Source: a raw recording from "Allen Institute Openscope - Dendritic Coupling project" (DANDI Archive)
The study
Awake, head-fixed mice, free to run on a wheel, watch Gabor-patch sequences and natural movies that become familiar and are violated in later sessions. A dual-beam two-photon mesoscope records two depths of visual cortex at once, to ask whether coupling between apical dendrites and cell bodies depends on how well visual input matches predictions.

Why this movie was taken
It is one excerpt of many recordings, not chosen for what it shows, from a session with regular sequences and no violations. Female mouse 621602 (Rbp4-Cre;Camk2a-tTA;Ai93, 161 days old), primary visual cortex; GCaMP6f in layer 5 pyramidal neurons brightens as calcium rises with activity. Left: nominal depth 18 µm, aimed at apical dendrites. Right: 349 µm, aimed at cell bodies. A bright cell can ghost at the same spot in the other panel (crosstalk). Blank screen 0 to 9.9 s, then Gabor sequences to the end (four 0.3 s images, then 0.3 s blank, every 1.5 s). Wheel speed is 0 cm/s except between about 19 and 28 s (2.1 s means of 1, 3, -1, -1). 160 frames over 42.55 s; each averages three denoised, motion-corrected raw frames (about 0.27 s), blurring fast events. Contrast is fixed, separately per panel; no scale recorded.

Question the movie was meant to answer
How does activity in each plane behave during the blank screen and the Gabor sequences, and is any of it shared between planes?

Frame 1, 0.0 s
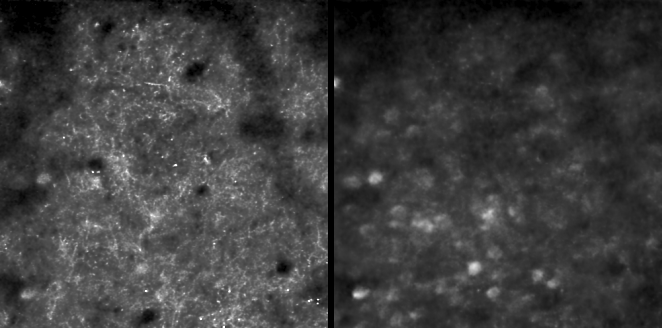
Layer 5 pyramidal neurons are the output cells of visual cortex, and each can receive input at two distant sites. Basal dendrites near the cell body are driven largely by local and thalamic axons, while the apical tuft in layer 1 also gathers feedback from higher areas. In other work, tuft input that coincides with backpropagating spikes can trigger dendritic calcium spikes and bursts. The recording asks how closely the two compartments' activity is linked as Gabor sequences replace a blank screen.

In the superficial plane, GCaMP6f fills a dense mesh of fine dendrites and bright puncta, interrupted by dark gaps that are probably blood vessels. In the deep plane, a few round cell bodies stand out from dimmer somata and out-of-focus neuropil. Several rounded blobs among the dendrites sit exactly where bright deep somata lie, so they are probably crosstalk rather than cells in layer 1.

The mouse is still and the screen is blank, so any activity now would be spontaneous. The brightest somata may hold calcium from recent spikes, but one frame cannot separate that from high indicator expression or resting fluorescence. Nor can it show which tuft branches belong to which somata.

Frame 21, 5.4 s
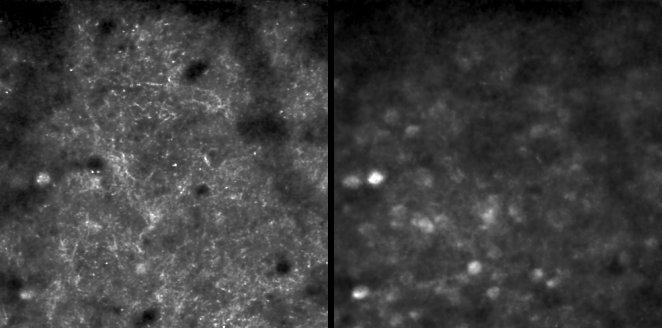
Layer 5 neurons are spontaneously active one by one, with no stimulus and no running to drive them. The bright soma near the medial or lateral edge of the field (orientation unknown) flares at about 1.9 s, fades through 4.5 s and is bright again by 5.4 s, probably two separate spike bursts. Another bright soma peaks between 0.8 and 2.4 s and a central cluster near 1.1 s, and both then dim, while a third bright soma barely changes, so its brightness reflects baseline fluorescence more than discrete bursts.

Tuft activity is sparser and briefer. A few short dendritic segments light up at 0.8 s, another pair at about 4 s and a hooked one at 4.3 to 4.6 s, each dark again within about a second. As the hooked segment lights, a small deep soma far to its side also flares, peaking at 4.3 s. They could share a parent, but several structures change in that half second, so one coincidence says little; the other segments could be local dendritic events or backpropagating spikes from somata outside the deep plane. The rounded superficial blob brightens with the twice-active soma at the same spot, which strengthens the crosstalk reading; it is not evidence of coupling.

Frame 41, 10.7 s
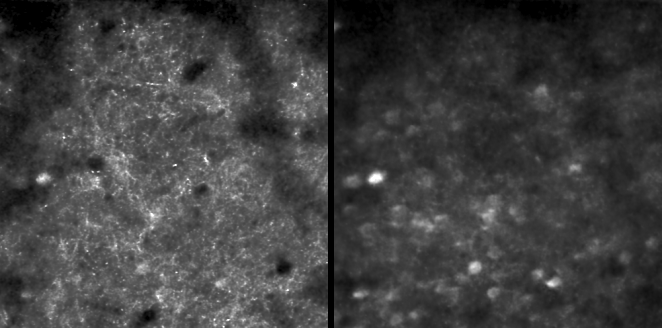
As the Gabors begin at 9.9 s, a few layer 5 neurons become active one by one, with no field-wide surge in either plane. The twice-active soma falls back by 7.2 s, stays quiet through 9.4 s, starts to rise just before onset and nearly doubles its signal within the first 0.3 s of images. Because the rise begins on the blank screen and this cell has already burst spontaneously, the coincidence with image onset is weak evidence for a visual response. A deep soma far from it climbs from about 8.8 s, peaks at 9.6 s and is already fading at onset, so its event is spontaneous. Two others brighten only by 10.7 s and are better candidates for visual drive, though one trial cannot show it. Meanwhile, the other bright soma near an edge declines slowly from 6.4 s, probably as its firing tapers.

In the tuft plane, a compact dendritic spot lights up at 10.4 to 10.7 s with no active soma below it, possibly a local event. The rounded glow over the twice-active soma flares with it, as crosstalk would. Real coupling remains undemonstrated.

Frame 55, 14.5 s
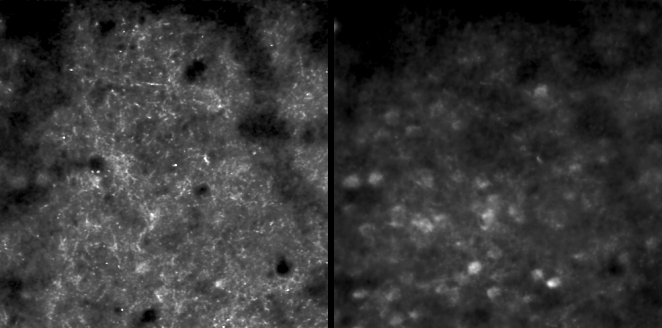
One layer 5 neuron and several tuft branches become active almost together, giving the first real candidate for activity shared between planes. At 11.0 to 11.2 s a deep soma that was already moderately bright flares to its highest level, while at least four short, separate dendritic segments in the superficial plane light up strongly. These segments match no deep soma in shape or position, so they are unlikely to be crosstalk, unlike the rounded glow directly above the soma.

The segments are almost dark again by 12.0 s, whereas the soma fades over seconds, probably because its larger volume clears calcium more slowly or because it keeps firing. They could belong to one neuron, through a backpropagating burst or dendritic spike, but one coincidence with no traced connection cannot show this.

The flare comes late in the sequence and is absent one sequence later, but the soma rises again, more weakly, at 13.7 to 13.9 s, at nearly the same phase two sequences on. Visual timing is therefore possible. The segments stay dark during that smaller rise, as if only the stronger burst engaged them. Other somata take turns: the neighbour of the fading edge soma peaks near 12.3 s and a distant one near 12.9 s. At 13.4 s a branched dendrite and two beaded thin processes glow briefly together in the tuft with no soma clearly sharing their timing, so they may be branches of a neuron whose soma lies outside the deep plane.

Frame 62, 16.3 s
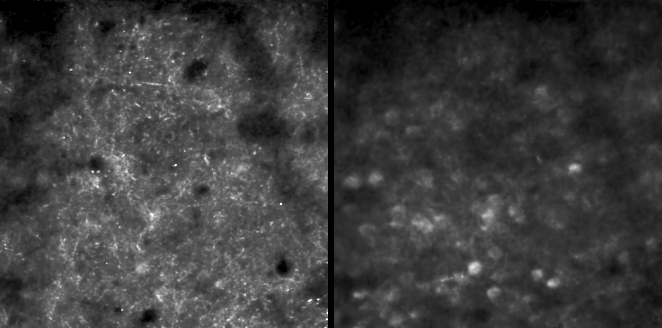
One layer 5 neuron fires a fresh burst, then a neurite in the deep plane and a few tuft branches become active separately. The soma is faint at 14.5 s, rises at 14.7 s, peaks at 15.0 s and has lost much of its signal by 16.3 s. That fits a short burst followed by calcium clearance. The rounded glow directly above it peaks with it, again probably crosstalk.

The burst follows sequence onset at 14.4 s, but the soma keeps dimming through the next onset at 15.9 s, so it does not repeat reliably.

From 15.8 s a thin, beaded process lights up beside a steadily bright soma, strongest near 16.1 s. It could be a basal dendrite or an axon; the adjacent soma does not brighten with it, so that cell may not be its parent. Puncta near one edge of the tuft plane brighten at about the same time. They lack a deep counterpart, so they are probably genuine local signals, but nothing ties them to this neurite.

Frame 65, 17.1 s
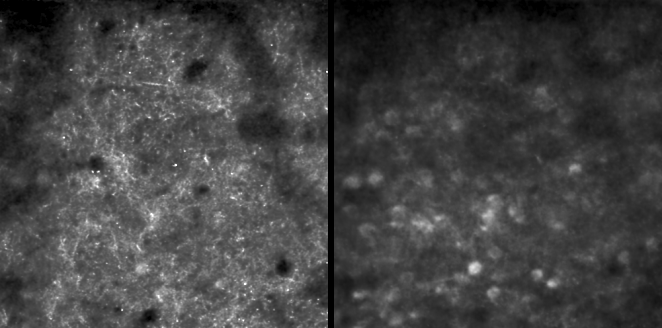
Activity is mostly winding down, as calcium clears from the structures that were recently active while most layer 5 somata hold steady. The beaded deep neurite is dimmer at 16.6 s and nearly back to background by 16.9 s, so its whole signal lasts about a second. The soma beside it stays just as bright throughout, further weakening the case that it is the parent cell. A separate, relatively isolated soma also dims steadily from 16.3 to 17.1 s, probably as firing stops or slows.

The puncta near the edge of the tuft plane fade over nearly the same period as the neurite. That parallel is weak evidence for a link, because unrelated brief events would decay similarly through clearance and GCaMP6f kinetics.

All this happens while Gabor images are still being shown, so continued stimulation is not sustaining these signals. Two dim deep somata brighten slightly by 17.1 s, but no strong new activity appears in both planes.

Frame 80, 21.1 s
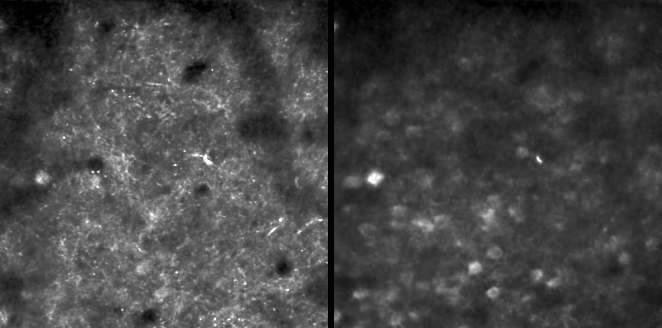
A few layer 5 neurons and tuft branches become strongly active shortly after the mouse starts to move, at about 19 s. Before that, the isolated soma finishes its decay. At 20.3 s a central cell and an irregular patch far from it flare together in the deep plane, then are back near baseline by 21.1 s, consistent with brief bursts. At 20.6 s a branched dendrite and two separate thin segments ignite in the tuft, strongest at 20.9 to 21.1 s. At 21.1 s the edge soma that was active on the blank screen is at its brightest of this interval.

Crosstalk now seems to run both ways: the soma has a superficial ghost, and the branched dendrite leaves a short streak in the deep plane. The thin segments have no deep match. These are the same three structures that glowed together, more weakly, at 13.4 s, so they are probably branches of one tuft. The edge soma is a poor candidate for their parent: it flares about half a second after they do, and it was quiet at 13.4 s.

In other work, locomotion and arousal raise V1 activity. Here the response stays sparse, and running could also shift focus slightly. The 13.4 s and 20.6 s tuft events fall at different sequence phases, so stimulus locking is not evident in this set.

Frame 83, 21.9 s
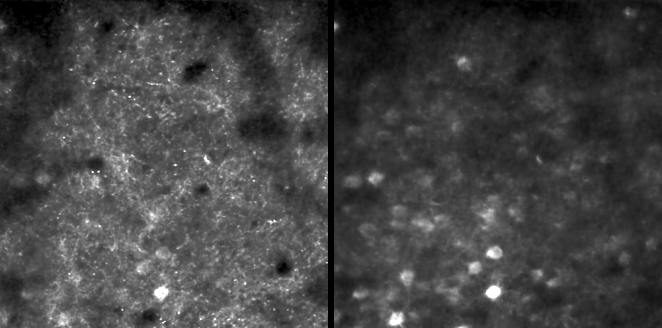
Several layer 5 neurons now become active within about half a second, the most synchronous somatic activity so far. One ring-shaped soma, its nucleus dark because GCaMP6f is largely cytoplasmic, begins to brighten by 21.4 s and is intensely bright by 21.9 s, suggesting a sustained burst. Its ring-shaped neighbour and at least three distant cells join between 21.7 and 21.9 s. Because many somata stay steady, a focus shift is an unlikely explanation.

Their rises span the last Gabor and the gap before the next sequence, while the mouse is in its running bout. Shared arousal or visual input could recruit them, but one trial cannot separate these causes.

The tuft plane shows no matching surge: its new rounded glows over active somata are probably crosstalk. The branched dendrite and its deep streak fade together, supporting crosstalk there too, and the thin segments go dark. Only a short beaded segment nearby lights up without a deep match, so somatic synchrony does not establish tuft coupling.

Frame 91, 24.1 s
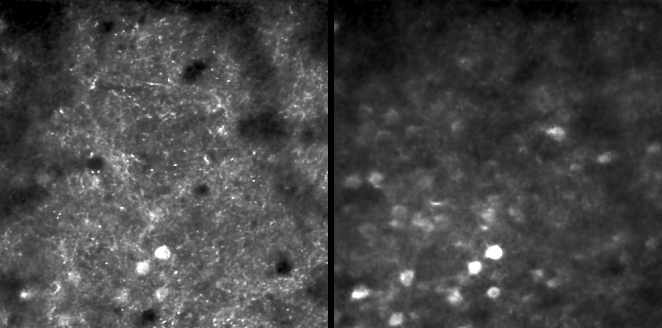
Three neighbouring layer 5 somata take turns bursting, so the earlier synchrony breaks up into staggered activity. The soma that was brightest at 21.9 s loses much of its signal by 22.7 s, a second flares at 23.0 to 23.3 s, and the third, previously ring-shaped, fills with signal by 24.1 s as the second fades. This order need not mean that one drives the next.

A wider group joins at 23.8 to 24.1 s, including several distant cells. One soma, active at 21.9 s and dim by 23.3 s, brightens again. This cluster comes early to midway through a sequence, whereas the previous one straddled its end, so fixed stimulus locking of the whole group looks unlikely; arousal during the wheel-movement bout remains possible.

Superficial rounded glows track these somata in position and timing, probably as crosstalk. So may an irregular spot beside a dark gap, because a deep soma at the same place flares with it. By 24.1 s, however, a hooked tuft segment and several fainter short segments brighten without deep matches. With so many cells active at once, this coincidence between planes points to no particular parent.

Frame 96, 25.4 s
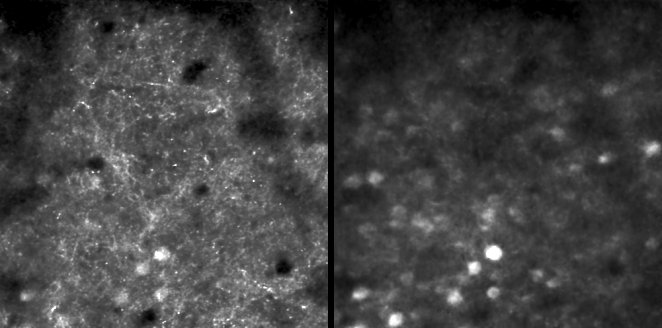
Layer 5 neurons keep taking turns instead of firing as a group, as the earlier cluster decays and new cells become active. One distant soma, already faintly lit, jumps by 24.4 s, peaks near 24.6 s and is mostly dim by 25.4 s, fitting a short burst followed by calcium clearance. Its matching superficial glow is probably crosstalk. After the next sequence starts at 24.9 s, a soma at the field edge and a second active cell brighten, possibly visually driven, but one trial cannot show this.

The brightest soma looks steady only because its signal saturates the display; its superficial ghost fades by 25.4 s, suggesting its calcium is falling.

Tuft branches turn over too: the earlier spot fades, while several thin segments light up from 24.4 s and a long beaded one by 25.2 s. None has a deep match, so these are probably genuine dendritic signals. With so many scattered events in both planes, chance overlap is likely, which weakens the earlier coupling candidates.

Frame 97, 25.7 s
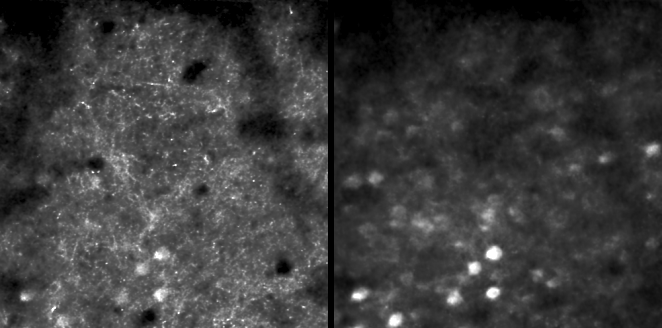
Two layer 5 neurons fire afresh while a neighbour winds down, so activity is still passing between cells. A ring-shaped soma near the brightest cell jumps from moderate to nearly saturated within one 0.27 s frame, its dim nucleus still just visible, suggesting a rapid burst of spikes. A more distant soma near the field edge, already active, brightens less, probably from additional spikes. Both rises fall around the second and third Gabors of the sequence, within the wheel-movement period, so vision, arousal and spontaneous firing all remain possible.

The brightest soma now visibly shrinks back from saturation and its superficial ghost dims, supporting the inferred calcium decline. Ghosts of the two rising somata brighten at matching positions, again as crosstalk would.

The long beaded tuft branch is already nearly dark, having been lit since only about 25.2 s. Its signal collapses as these somata rise, so the tuft shows no matching dendritic activation that would link it to their bursts.

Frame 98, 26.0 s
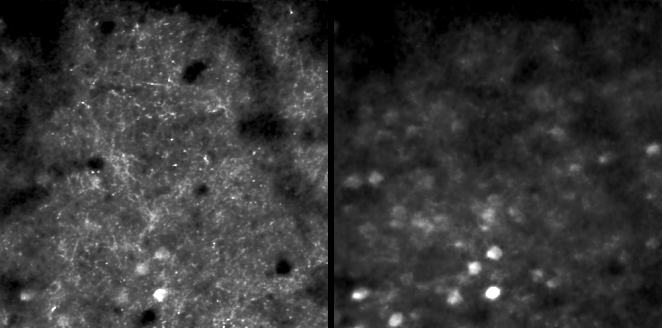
One layer 5 neuron keeps firing while most of its recently active neighbours wind down. The ring-shaped soma brightens further and its dim nucleus vanishes into display saturation, so GCaMP6f need not have entered the nucleus. Its superficial ghost intensifies too, supporting a real calcium rise and probably continued spiking.

The formerly brightest soma falls well below saturation, losing about 30% of its signal in 0.27 s and confirming the decline inferred earlier. Its signal is now uneven across the cell body, which could reflect the optical section or another structure overlapping it. Several distant somata, including those near the field edges, lose 15 to 30% over the same step. Part of this is not calcium: background and steady somata in both planes are also dimming, the steady somata by up to about 10%, as a small tissue displacement or a change in blood volume after movement could cause. The larger losses still fit calcium clearance after firing slows.

The one clear rise runs against this general dimming, during the fourth Gabor, arguing against a uniform visual or arousal response. The tuft mesh dims with the rest of the field and its main changes are ghosts, so the sustained somatic burst has no visible dendritic partner.

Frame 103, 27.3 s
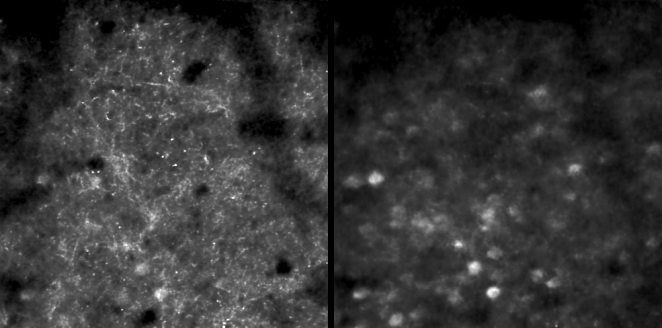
Layer 5 activity passes to a new set of neurons as the previous bursters wind down. The ring-shaped soma drops below saturation by 26.5 s and keeps dimming along with its superficial ghost, which fits calcium clearance after its burst. Its rim is again brighter than its centre, supporting the view that saturation had only hidden the nucleus. The formerly brightest soma also fades. Both planes have dimmed throughout since 25.4 s, so the drops to 26.5 s overstate the loss of calcium, but these cells keep falling after the background has steadied.

Another soma flares by 26.8 s and is already falling at 27.3 s. A distant cell rises with it more weakly, then two others brighten at 27.0 to 27.3 s. These staggered rises follow the sequence onset at 26.4 s, so visual drive is possible, but the same cells did not flare together after the previous onset.

A compact deep spot peaks at 27.0 s with an elongated superficial signal at the same position; this is probably crosstalk, in an uncertain direction. A pair of tuft puncta from 26.5 s and a hooked segment at 27.3 s lack deep matches, so they are probably local signals. A distant deep soma starts to brighten as the hooked segment does, but both are weak and parentage is unknown.

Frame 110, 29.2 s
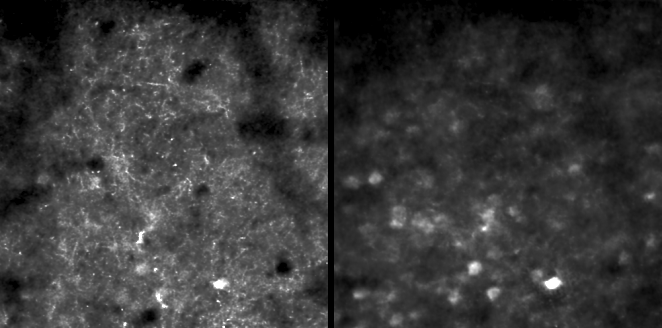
The layer 5 soma and tuft branches that flared together at 11.2 s do so again, making this the strongest case for activity shared between planes. After most recent bursters have wound down, the soma rises slightly at 28.6 s, jumps at 28.9 s and saturates by 29.2 s, suggesting a strong burst. At 28.9 s two thick, irregular dendritic segments, a spot between them and a tip near the field edge ignite. All four lit with this soma's previous strong burst and have been dark otherwise. Their rises match this cell's far better than any other soma's, so a chance pairing is now unlikely; a shared parent neuron, through a backpropagating burst or dendritic spike, is the simplest explanation. The path between them is untraced, and another cell that fires in step could own the branches.

The rounded glow directly above the soma is probably crosstalk, but the segments lie to its side. One sits above the formerly ring-shaped soma, which is dimming and was quiet at 11.2 s, so it is not that cell's ghost. The other leaves only a faint streak in the deep plane, probably crosstalk in the opposite direction.

Both bursts come about 1.1 s into a sequence, around its fourth Gabor, so visual timing is plausible. Wheel movement ended near 28 s, so running is not needed to accompany this activity.

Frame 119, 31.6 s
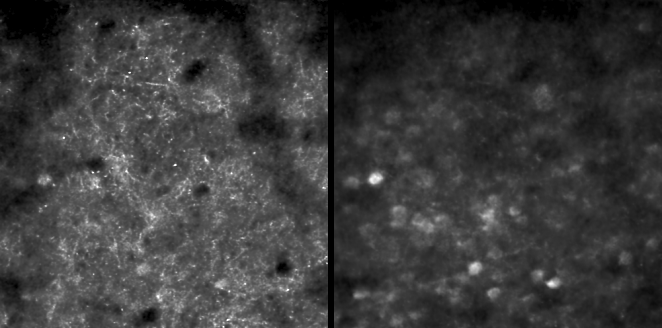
The bursting layer 5 soma slowly clears its calcium while its probable tuft branches go dark much sooner. The segments have already dimmed at 29.4 s, the lower one more, and are almost at background by 30.0 s. The soma stays saturated through 29.4 s and is still above its resting level at 31.6 s. The same contrast followed the 11.2 s burst, so it is a repeatable feature of this pairing. In other work calcium signals decay more slowly in layer 5 somata than in their dendrites (PMC6974354), so it needs no extra firing, though the soma may also have kept spiking. The soma's superficial ghost dims with it, as crosstalk should.

A compact deep spot beside the central cluster also fades by 30.0 s. It could be a dendrite crossing the plane, but its parent is unknown.

Activity then passes on: two abutting deep structures, probably neighbouring somata, brighten in turn at 29.4 s and 30.5 s. At 31.6 s the soma near the field edge that was active on the blank screen flares mid-sequence, with a matching superficial ghost. The mouse is still, and the tuft adds only scattered puncta without deep matches.

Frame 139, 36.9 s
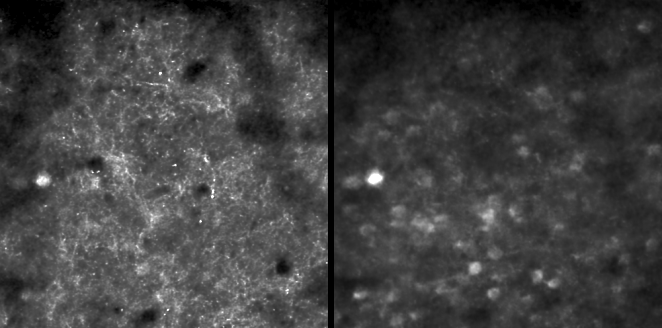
A soma near the field edge, which flared around 31.6 s, dims by 32.4 s, stays modest through 35.1 s, then saturates by 36.1 s, suggesting a renewed strong burst. Its superficial ghost follows the same course. Both flares come about 0.7 s into a sequence, as did this cell's flares at 21.1 and 27.3 s, to within one frame. This suggests a response timed to the third Gabor, although most sequences bring none. In a related version of this stimulus the mean orientation changes from sequence to sequence (PMC10860604), so a tuned cell could answer only some of them.

Tuft activity overlaps several somatic episodes. At 32.1 to 32.7 s three thick dendritic segments light up as a distant deep soma flares and several others brighten. The same segments, the hooked one most clearly, glowed faintly when that soma brightened at 27.6 s, so they probably form one tuft and this soma is a possible parent, though they stayed dark when it flared at 12.9 s. At 34.3 to 34.6 s several short segments light with another flaring soma, a new coincidence. At 36.1 s separate segments ignite with the edge soma, but the comparable burst at 9.9 s did not light them, which weakens that pairing. Each set is dark within about a second, while the somata fade more slowly.

A new beaded dendrite appears at 36.9 s. The mouse is still, so locomotion is not required for these bursts.

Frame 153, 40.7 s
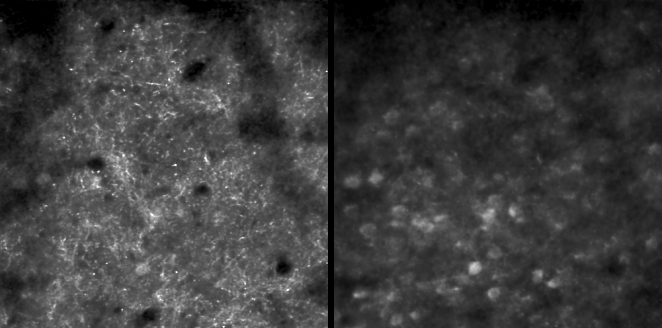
Layer 5 neurons and tuft branches briefly become active together again, but a later strong somatic burst has no clear tuft partner. At 37.5 s a soma at the opposite field edge from the declining burster flares as a branched dendrite beside a large dark gap and several shorter segments ignite. The segments lack deep matches, so they are probably genuine. They are dark by 38.3 s, while the soma fades more gradually. This soma burst about as strongly at 25.4 s without these branches lighting, so it is a doubtful parent.

At 39.3 s a soma beside the central cluster saturates with a matching superficial ghost, yet no strong thin segments ignite with it. Its tuft may lie outside the field, or its spikes may not have reached the tuft; in other work about 40% of layer 5 somatic calcium events fade before the distal tuft (PMC6974354). Most of its signal is gone by 40.1 s, so somatic calcium can clear quickly; the first burster's slower decline, from 36.9 to about 40 s, probably reflects a larger calcium load or continued firing.

Both flares occur during Gabors, but in different cells. By 40.7 s both planes are quiet despite continuing stimulation, so the sequences alone do not sustain strong activity.

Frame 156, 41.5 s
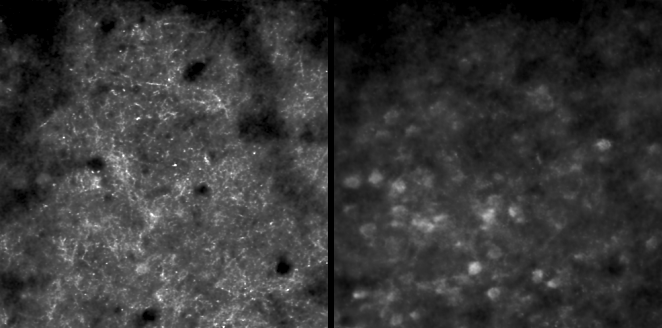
Two layer 5 neurons and a few tuft branches become active together again, ending the brief lull while the mouse is still. Between 40.9 and 41.2 s, a distant soma and another above the central cluster brighten from near background, each by a moderate amount that suggests short bursts. At 41.2 s a thin oblique tuft segment near the field edge and a second short segment also light up. Neither has a clear deep match, so they are probably genuine dendritic signals. The oblique segment fades markedly by 41.5 s, while the second is still nearly as bright and both somata remain bright, so the usual contrast between brief dendritic and slower somatic calcium is only partly repeated.

The rises span the end of one sequence and its gap, before the next onset at 41.4 s, so that onset cannot be their cause. Both planes dim slightly overall by 41.5 s, so a general change in brightness or focus cannot explain these local rises. Shared parentage remains untraced: these structures have not lit together before, so unlike the pairing seen at 11.2 and 29.2 s this one could be chance.

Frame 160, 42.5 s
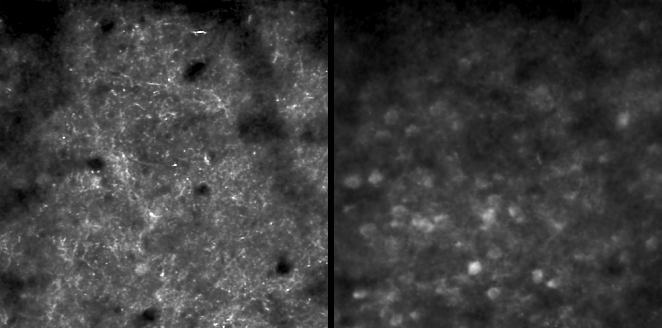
Layer 5 activity passes on once more, with no burst clearly shared between planes. The two somata that were bright at 41.5 s lose most of their signal by 41.7 s and are near background by 42.0 s, fitting small, brief bursts. A general dimming of both planes through 41.7 s, followed by recovery, adds to this fall, but is far smaller than it. Somatic calcium here outlasts the dendritic signals only briefly.

Another soma near the field edge brightens gradually from 41.7 to 42.5 s, by more than the general recovery, probably through repeated spiking over successive Gabors, although visual drive remains unproven. Several short tuft segments light up at 41.7 to 42.0 s and fade while this soma keeps rising. A separate thin segment, faint at 42.0 to 42.3 s, becomes intense only at 42.5 s. None has a clear deep match, so these are probably genuine dendritic signals, with unknown parents.

The excerpt thus ends with sparse, shifting activity in both planes. Most onsets that overlap between planes do so once and could be chance; the soma and tuft branches that flared together at both 11.2 and 29.2 s remain the exception.

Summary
Layer 5 pyramidal neurons combine inputs near the soma with inputs to an apical tuft; other work shows that spikes and dendritic events can trigger each other. Here GCaMP6f reported sparse, shifting calcium signals in both planes, over a background of steadily bright somata. During the blank screen (0 to 9.9 s), single somata flared (about 1.9, 5.4, 9.6 s) and short tuft segments lit briefly (0.8, 4.5 s). Gabor onset brought no field-wide surge. A soma and at least four tuft segments flared together at 11.2 s; activity then wound down by 17.1 s. Around the wheel movement (about 19 to 28 s), somatic activity was strongest: several cells rose together at 21.7 to 21.9 s, then neighbours burst in turn through 26 s, when both planes also dimmed overall. At 29.2 s the soma and segments of 11.2 s flared together again. Strong bursts continued with the mouse still (36.1, 37.5, 39.3 s), some with brief tuft activation. Both planes were quiet at 40.7 s, and scattered activity resumed by 42.5 s.

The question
The movie answers this partly. Sparse somatic and dendritic events occur on the blank screen and throughout the Gabors, with no population response at sequence onset. Some cells nevertheless burst repeatedly at their own point in the 1.5 s sequence: one edge soma flared about 0.7 s in at 21.1, 27.3, 31.6 and 36.1 s, while skipping most sequences. This suggests visual timing. Ten seconds of blank screen, and running during the Gabors, prevent a fair comparison. Some activity is probably shared between planes. The same four unmatched tuft segments lit with the same soma at 11.2 and 29.2 s and at no other time, which chance hardly explains, although their connection is untraced. Other pairings are weaker: those at 34.5 and 41.2 s occurred once, and the somata paired with segments at 32.4, 36.1 and 37.5 s had burst strongly before without them. Strong somatic activity at 21.9, 26.0 and 39.3 s lacked a clear tuft partner. Rounded superficial glows matching deep somata (25.4, 31.6 s) are probably crosstalk, not coupling.

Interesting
One soma's two strong bursts (11.2, 29.2 s) each came with the same tuft segments, about 1.1 s into a sequence, while its smaller rise at 13.9 s, at nearly the same phase, did not light them. This fits other work, in which almost all layer 5 tuft events accompany somatic ones but about 40% of somatic events fade before the distal tuft (PMC6974354). I am confident of the repeat, less so that one cell owns both. Test by tracing the apical trunk in a structural stack and comparing burst size with tuft recruitment over the full session.

Tuft branches also repeated as sets without a convincing soma: three at 13.4 and 21.1 s, three others faintly at 27.6 s and strongly at 32.4 s. They may be branches of one neuron whose soma lies outside the plane. Confidence is moderate, from two events each. Test by clustering dendritic segments over the whole recording.

Neighbouring somata burst in succession between 21.9 and 26.0 s, around a running bout. This could reflect shared local input or arousal with different cellular timing, or independent bursts. I am confident of the order, but not of any interaction. Test whether it recurs across running bouts and exceeds shuffled data.

